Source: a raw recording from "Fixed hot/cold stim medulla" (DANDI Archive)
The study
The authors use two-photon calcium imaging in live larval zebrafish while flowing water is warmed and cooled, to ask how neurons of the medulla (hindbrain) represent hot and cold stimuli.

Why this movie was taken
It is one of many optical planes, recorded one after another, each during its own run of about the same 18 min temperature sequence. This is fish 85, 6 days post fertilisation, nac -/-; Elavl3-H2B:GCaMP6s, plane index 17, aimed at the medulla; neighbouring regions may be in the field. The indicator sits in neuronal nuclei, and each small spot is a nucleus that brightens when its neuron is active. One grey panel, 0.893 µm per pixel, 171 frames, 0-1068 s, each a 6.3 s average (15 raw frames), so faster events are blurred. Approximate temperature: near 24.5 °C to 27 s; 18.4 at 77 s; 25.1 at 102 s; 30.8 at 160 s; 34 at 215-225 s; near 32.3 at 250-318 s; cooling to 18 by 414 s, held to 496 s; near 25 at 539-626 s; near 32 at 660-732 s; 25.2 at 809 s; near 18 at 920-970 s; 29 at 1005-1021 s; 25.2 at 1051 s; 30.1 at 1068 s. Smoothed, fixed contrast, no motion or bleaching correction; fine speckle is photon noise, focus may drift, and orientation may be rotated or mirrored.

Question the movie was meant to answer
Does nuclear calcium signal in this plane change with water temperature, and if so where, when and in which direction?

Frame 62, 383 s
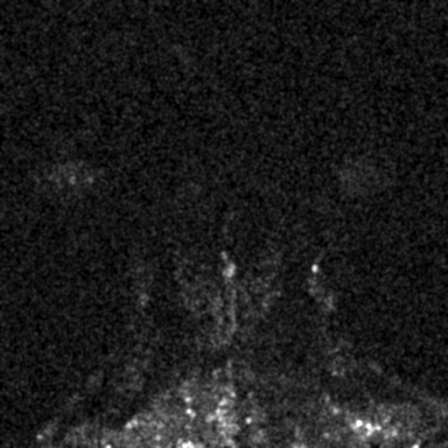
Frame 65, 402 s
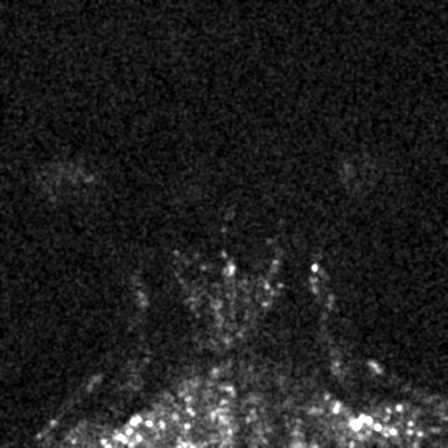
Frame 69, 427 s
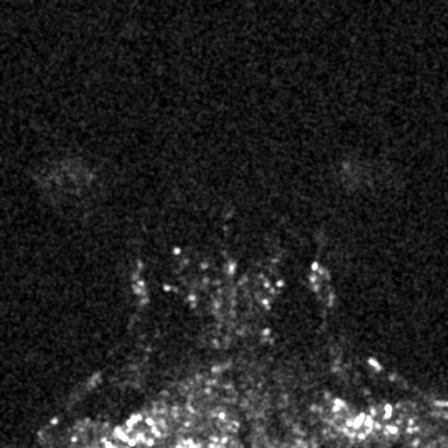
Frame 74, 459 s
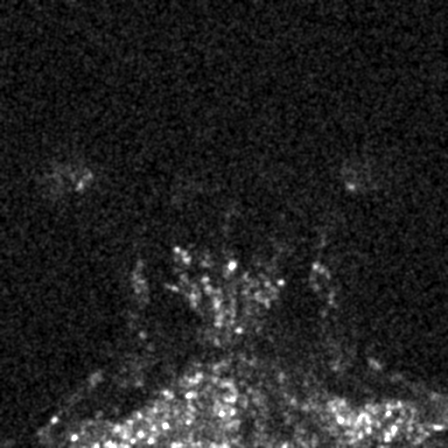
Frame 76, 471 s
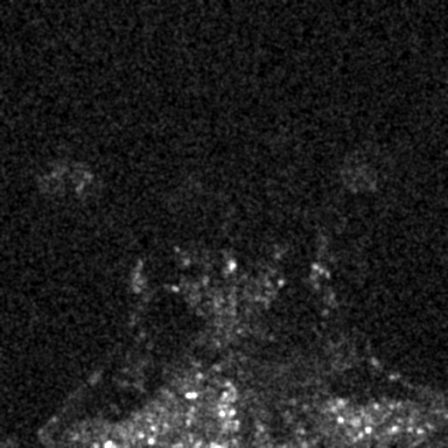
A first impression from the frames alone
A midline neuron whose activity at about 25 °C depends on whether that temperature was reached by cooling or by warming. Seen: the nucleus strengthens early in the second and third long coolings, while the water is still warmer than baseline. It stays clearly bright at 823, 854 and 880 s, including the near-plateau at 24-25 °C reached by cooling. At 578 and 609 s it is at most a faint patch, although the water is also about 25 °C after warming from 18 °C. It also stays bright through both 18 °C holds and loses its signal on rewarming. Neither a fixed cold threshold nor a pure cooling-rate detector explains all of this. Inference: the cell may compare present temperature with a running average over minutes, or hold a 'colder than before' state. Known: hindbrain circuits in larval zebrafish transform temperature level and rate of change; I am not citing a specific match to this cell.

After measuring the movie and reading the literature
Cold-responsive neuron whose signal depends on temperature history
In one larval zebrafish, a midline brain cell that brightens in the cold was almost three times brighter near 25 °C after one long cooling than after warming, but a brief later cooling did not do this, which suggests a cold-sensing cell whose response also depends on recent temperature.

One nucleus in one run, on the midline, is cold-responsive and depends on thermal history; tests that would identify the mechanism or find the same cell again could not be run. Adjacent planes of fish 85, tail movement and true 25 °C holds from both sides were not supplied.

Seen: near 25 °C it reads 0.42 after the long cooling and 0.15 after warming, with no overlap between frames. The effect also appears without registration. It is not universal. Two of three coolings give a high signal at 25-27 °C; the brief cooling at 1021-1051 s does not, reading 0.17-0.22, like warming visits. At 21 and 23 °C all three coolings exceed all three warmings.

The main danger is focus. Tissue moves with temperature, and in four of five other movies the two windows show different sections, which would manufacture such a result. Here sections are nearly the same: neighbouring spots vary with a log-ratio SD of 0.20, close to noise, while the nucleus changes by 0.81. Yet structural components covary with temperature and regress 79% of the trace, so a minor focal contribution remains possible. Display clipping is negligible in the compared windows but marked in the cold holds, so modest fading there could be hidden. Averaging and smoothing would not create the difference.

Neither a fixed threshold (R2 0.75) nor pure cooling rate (0.55) describes the trace, as the reader argued. Level plus rate (0.85), level minus a running average (0.86), partial subtraction of an average (0.88) and a bistable switch (0.83) come close to one another. Held-out fits give 0.75 for level plus rate and 0.78 for the running average, against 0.67 for level alone. The weak third cooling follows the preceding cold hold, as a running average predicts. This is mild support, not a decision. Slow calcium decay alone predicts the opposite sign.

A similar response appears in one other fish. In fish 71, 12 of 87 cold-on peaks met the criterion and 1 showed the reverse; two checked against neighbours stand clear of focal change. In the main movie only 3 of 74 met it, so I claim nothing about cold cells in general.

The nearest paper opened, PMC12151342, reports that larval zebrafish swimming uses both temperature and its change; fly cold cells combine persistent and transient signals. What is left is a single-cell zebrafish example over minutes. My inference is a cold cell with slow partial adaptation or added rate sensitivity. Z-stabilised holds of several minutes at 25 °C, approached from above and below, would decide.

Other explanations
1) Nucleus partly leaves the plane after warming. For: severe temperature-history focal mismatch in 4 of 5 other movies; image shifts up to 4.7 px here follow warming; five structural components, themselves temperature-linked, regress 79% of the trace. Against: neighbours stable, a faint body stays in place, and at 854-860 s the structure is close to the warmed-window state while the nucleus reads 0.40-0.43. About 0.10 as main cause; a minor contribution is likely.
2) Fixed cold threshold. For: the cooled window is up to 1.2 °C colder; held-out R2 still 0.67. Against: two of three coolings give 0.40-0.47 at 27 °C, above all 25 °C warming visits. About 0.04.
3) Pure cooling-rate detector with slow decay: R2 0.549, sustained signal in 82 s holds, weak third cooling. About 0.02.
4) Bistable 'colder than before' state: not excluded (R2 0.829); intermediate graded values do not need it. About 0.06.
5) Behaviour or arousal linked to temperature: no tail record, untested. About 0.03.
6) Temperature dependence of GCaMP: neighbours and surround do not follow. Under 0.01.

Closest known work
Nearest, PMC12151342 (passages read): in larval zebrafish, swim initiation depends on absolute temperature and its change, and previously identified mixed-selectivity neurons encode temperature and behaviour. Same: level and change combine. Different: no single cold cell compared at matched temperatures after cooling and warming over minutes, in the passages read.
PMC10624821 (passages read): Drosophila thermosensory cells range from non-adapting thermometer cells to fast-adapting rate cells; cold receptor terminals show persistent and transient calcium signals. Different: fly, mostly faster changes.
PMC4843090 (passages read): review of insect cold receptors excited by cooling and inhibited by warming.
Zebrafish hindbrain heat-circuit papers tried by guessed ids were not in the open collection; my memory of heating- and cooling-type cells with different adaptation is a lead, not a test.
Left as new: one zebrafish nucleus with this history dependence over minutes, a new example and not a new principle.

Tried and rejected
Lateral motion: corrected, effect stays; also present unregistered. Bleaching or background: flat. Clipping: absent or negligible in both 25 °C windows, present in the cold holds. Averaging to 6.3 s frames, 1.3 px smoothing and gamma cannot create a minutes-long difference between two windows treated alike, but they hide fast events; the excerpt is nearly the whole run (raw frames 1-2565 of 2576). A single optical plane leaves axial movement as the one processing-independent risk.
Automatic count, main movie: 1129 candidate peaks, 74 cold-on, 3 brighter after cooling by my criterion, 0 the reverse: uncommon here. f71: 87 cold-on, 12 brighter after cooling, 1 the reverse. Two of those 12 were checked against neighbours and pass: log ratio 0.91 against neighbours -0.18 (SD 0.24, n=17), and 1.44 against 0.06 (SD 0.18, n=11). Two near y 421-424 are insecure because local tissue moved; the x281,y126 cell fades in the cold holds and is another response. Hits in f76 (19 and 51) and f90 z13 (6, with 6 the reverse) were rejected: sections differ. f90 z2 had 0 hits among 120 cold-on peaks and 1 the reverse, not counted as absence for the same reason. No search quota was left for a last literature check.

